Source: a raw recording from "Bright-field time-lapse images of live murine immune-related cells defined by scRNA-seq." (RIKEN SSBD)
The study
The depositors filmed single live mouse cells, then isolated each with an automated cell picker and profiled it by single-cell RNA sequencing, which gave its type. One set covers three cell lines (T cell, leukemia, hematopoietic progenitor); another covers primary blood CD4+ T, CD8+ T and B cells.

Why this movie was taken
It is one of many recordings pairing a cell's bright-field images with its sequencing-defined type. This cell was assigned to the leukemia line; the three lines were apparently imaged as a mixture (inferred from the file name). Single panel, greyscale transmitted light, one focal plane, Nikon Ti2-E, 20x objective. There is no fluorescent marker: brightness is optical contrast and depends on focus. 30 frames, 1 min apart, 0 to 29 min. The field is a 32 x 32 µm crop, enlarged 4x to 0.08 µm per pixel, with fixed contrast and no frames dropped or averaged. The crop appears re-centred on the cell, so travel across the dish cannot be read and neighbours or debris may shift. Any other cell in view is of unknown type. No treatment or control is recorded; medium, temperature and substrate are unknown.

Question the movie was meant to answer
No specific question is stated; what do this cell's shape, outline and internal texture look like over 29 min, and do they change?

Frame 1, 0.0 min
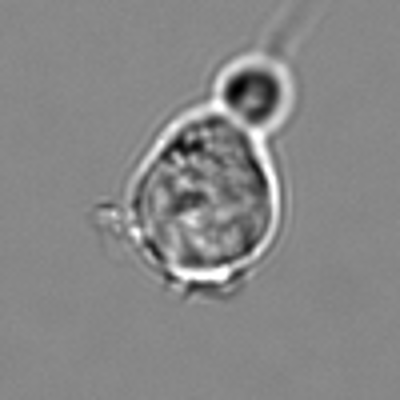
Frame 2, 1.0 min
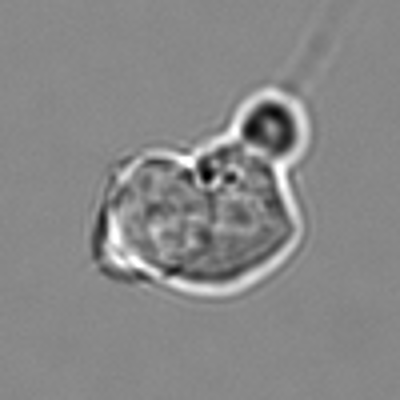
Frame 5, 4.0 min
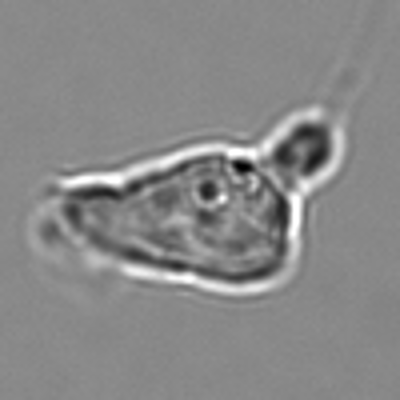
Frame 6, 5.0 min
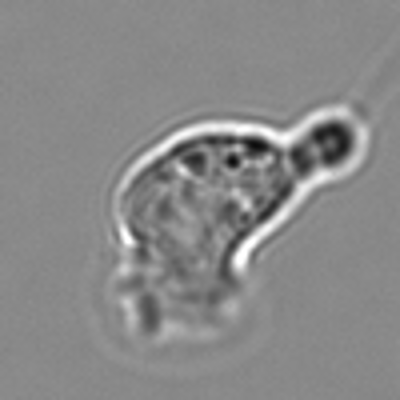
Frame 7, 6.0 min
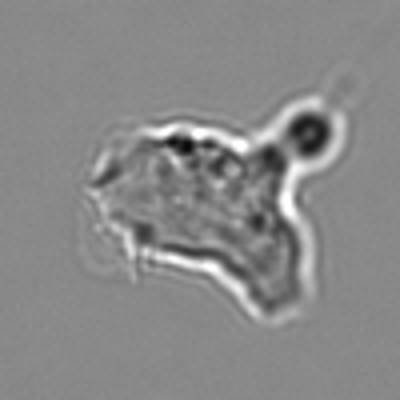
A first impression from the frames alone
The knob may be held in place by a taut external tether rather than by the cell's rear polarity. In the frames, fronts form on several sides of the body, but the knob stays within roughly a quarter to a third of the circle of fixed image directions. It does so even when the front lies beside it (17 and 22 min). Wherever the strand can be seen it is straight, often as two blurred parallel lines. By eye its bearing changes slowly, by about 60 to 70 degrees between about 8 and 29 min, mostly in the second bout of travel. A straight line that swings as the cell moves looks more like a suspended fibre under tension than a trail glued along the path. Inference: the strand may be anchored outside the view (on substrate, debris, a neighbour or a sister cell), with the knob as the swelling where it pulls on the cell. A free strand and knob aligned by medium flow would look similar; in other work, lymphocyte uropods can be turned by flow like a wind vane. Both compete with the notes' uropod reading, because the knob would trail simply whenever the cell moves away from the pull.

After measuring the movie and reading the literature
Crawling cell's strand points back to one spot
In one crawling leukaemia cell, a thin straight strand on the rear knob kept pointing, from minute 5 on, towards nearly the same spot near where the cell began, instead of along its path or in one fixed direction, as a line held or dragging at its far end would.

What could not be tested comes first. The far end is outside the crop, there is no label, z-stack or cut, and the only other stranded cell gave no usable pivot test (0 of 1). Material, tension and cause are therefore inferred. The geometric result rests on one cell.

The cell crawls with a dark round knob on one side and a faint straight line leaving it, clear in 24 of 30 frames. The depositors' crop follows the cell, but faint background texture registers well between frames, which restores the knob's path: 110 um travelled, 54.6 um net.

In those coordinates the extended lines of 19 clear frames from frame 6 on meet near one point, close to where the knob began, with an rms miss of 1.05 um. A pivot fitted on frames 6-22 predicts all eight later bearings to 3.6 deg rms; one constant direction, as steady flow would give, misses by 52 deg. When the cell moved sideways (frames 23-24), the line pointed to the old spot, not along the path. A glued trail or steady current explains this poorly.

The reader's anchor needs narrowing. The swing is concentrated between frames 22 and 25. Frames 1-5 do not fit the pivot, and in frame 9 the line is visible about 3 um past it. A strand of about 27 um whose far end drags when tight fits all 26 scored frames equally well (3.2 deg). Held and dragged ends cannot be told apart; absence of obvious slack only hints at tension.

The claim that the tether, rather than rear polarity, holds the knob is weaker. Knob side follows the pivot with 20 deg rms against 55-77 for recent travel, but typical (median) errors for 3-5 min travel are also about 20 deg. In frames 21-22 knob and strand part by about 55 deg. A strandless sibling keeps its knob on one broad side, and the main cell shows no recoil. The stranded sibling's two fast reversals are suggestive only.

Could processing have made it? Enlargement cannot create a line that turns with the knob, and no frames were averaged. Cropping hides the far end and truncates the line; restored positions assume that the background texture is fixed to the dish or that the stage returns accurately. One-minute sampling hides how the swing occurred.

The nearest work opened is on load-bearing tethers of rolling neutrophils (PMC4928115). What remains new is one crawling leukaemia cell whose strand points back to an earlier position. The record does not mention it. I file it as a new case of a known kind.

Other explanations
1. Towed strand about 27 um long whose far end drags once tight: 3.2 deg over all 26 scored frames including 1-5, against 3.1 deg for a fixed pivot in 6-30 only. Equal fit and wider reach. Against its purely passive, inextensible form: in frames 13-16 and 22-24 the gap is 3-4 um shorter than the strand, so it should slacken, yet clear frames stay within about 4 deg of the chord and weak frame 23 within 7-10 deg. That slack would be visible is my inference; the short traced segment alone cannot exclude it, nor can slack in z. About 40%.
2. Medium flow: constant direction misses by 27 deg overall and 52 deg in frames 23-30. A change of flow exactly as the knob moved 11 um sideways is not excluded. About 4%; no neighbouring strands could be examined.
3. Trail glued along the path: errors 21-80 deg in frames 19-30. Cannot be separated from a tether in frames 6-16. About 4%.
4. Ordinary uropod polarity places the knob and the strand merely trails: not excluded. Strandless plate16_7 keeps its knob on one broad side (circular SD 37 deg, here 29.5), and 3-5 min travel predicts the typical frame about as well. About 65% as main cause of knob position.
5. Fixed optical pattern: rejected; the strand moves with the knob and rotates.
6. Far end on a neighbour, sister cell or debris: not testable in the crop.

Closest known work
PMC4928115 (nearest; opened, passages): rolling mouse neutrophils form 1-30 um tethers anchored to the substrate; breaking one makes the cell jump, so they bear load, and off-centre tethers make the cell pivot. Same: long line from the cell to a held point. Different: strong flow and selectin rolling. Left as new: in a crawling leukaemia cell with no flow recorded, the strand keeps pointing to an earlier position through a 45-60 deg swing.
PMC10431918 (opened, passages): neutrophil uropods stay attached and elongate before release. Different: the uropod itself sticks; the passages show no suspended swinging strand.
PMC9763939 (opened, passages): B-leukaemia/lymphoma lines crawl with uropods; ROCK inhibition gives elongated cells, put down to failed rear release; other lines oscillate about one spot through protrusive activity. No strand in the passages returned.
PMC8230032 (abstract only): review of roughly 20 um leukocyte tethers under flow.
PMC9786993 (abstract only): retraction fibres left in the wake of migrating cells.
The wind-vane uropod work was searched for and not found, so it was not read.

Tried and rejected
Display-gain sheets hid the strand; smoothed, median-subtracted images were used.
One anchor for all frames: rejected, 9.1 deg.
Frames 25-30 alone do not locate the pivot: best fit (22, 27) um, bootstrap y 23-50, because the cell then runs nearly along the strand. The localisation rests on comparing earlier with later lines.
Strand-knob difference has SD 21.6 deg: they are related, not locked.
No recoil in the main movie: largest one-minute approach of the body to the pivot 3.8 um. This does not support strong elastic pull.
plate16_36: lines of frames 3-12 share bearings 155-173 deg and meet roughly at (-15,-4) um, but the cell also travelled along that line; of two later fits, frame 19 is plainly a mis-detection, so no pivot test. The cell reversed 31 um (frames 12-13) and 23 um (20-21) in a minute, towards the strand side. These rest on non-adjacent pairs (z 29-51, second peaks 14-18); the adjacent pairs were ambiguous (13.7 against 12.6; 16.7 against 15.3). Self-reversal or the crop switching to another cell is not excluded.
Early registration of plate16_36 and plate16_7 had conflicting pairs. A robust re-solve joined plate16_36; plate16_7 stayed in several pieces, so its path was not used. Its knob positions were read by eye.

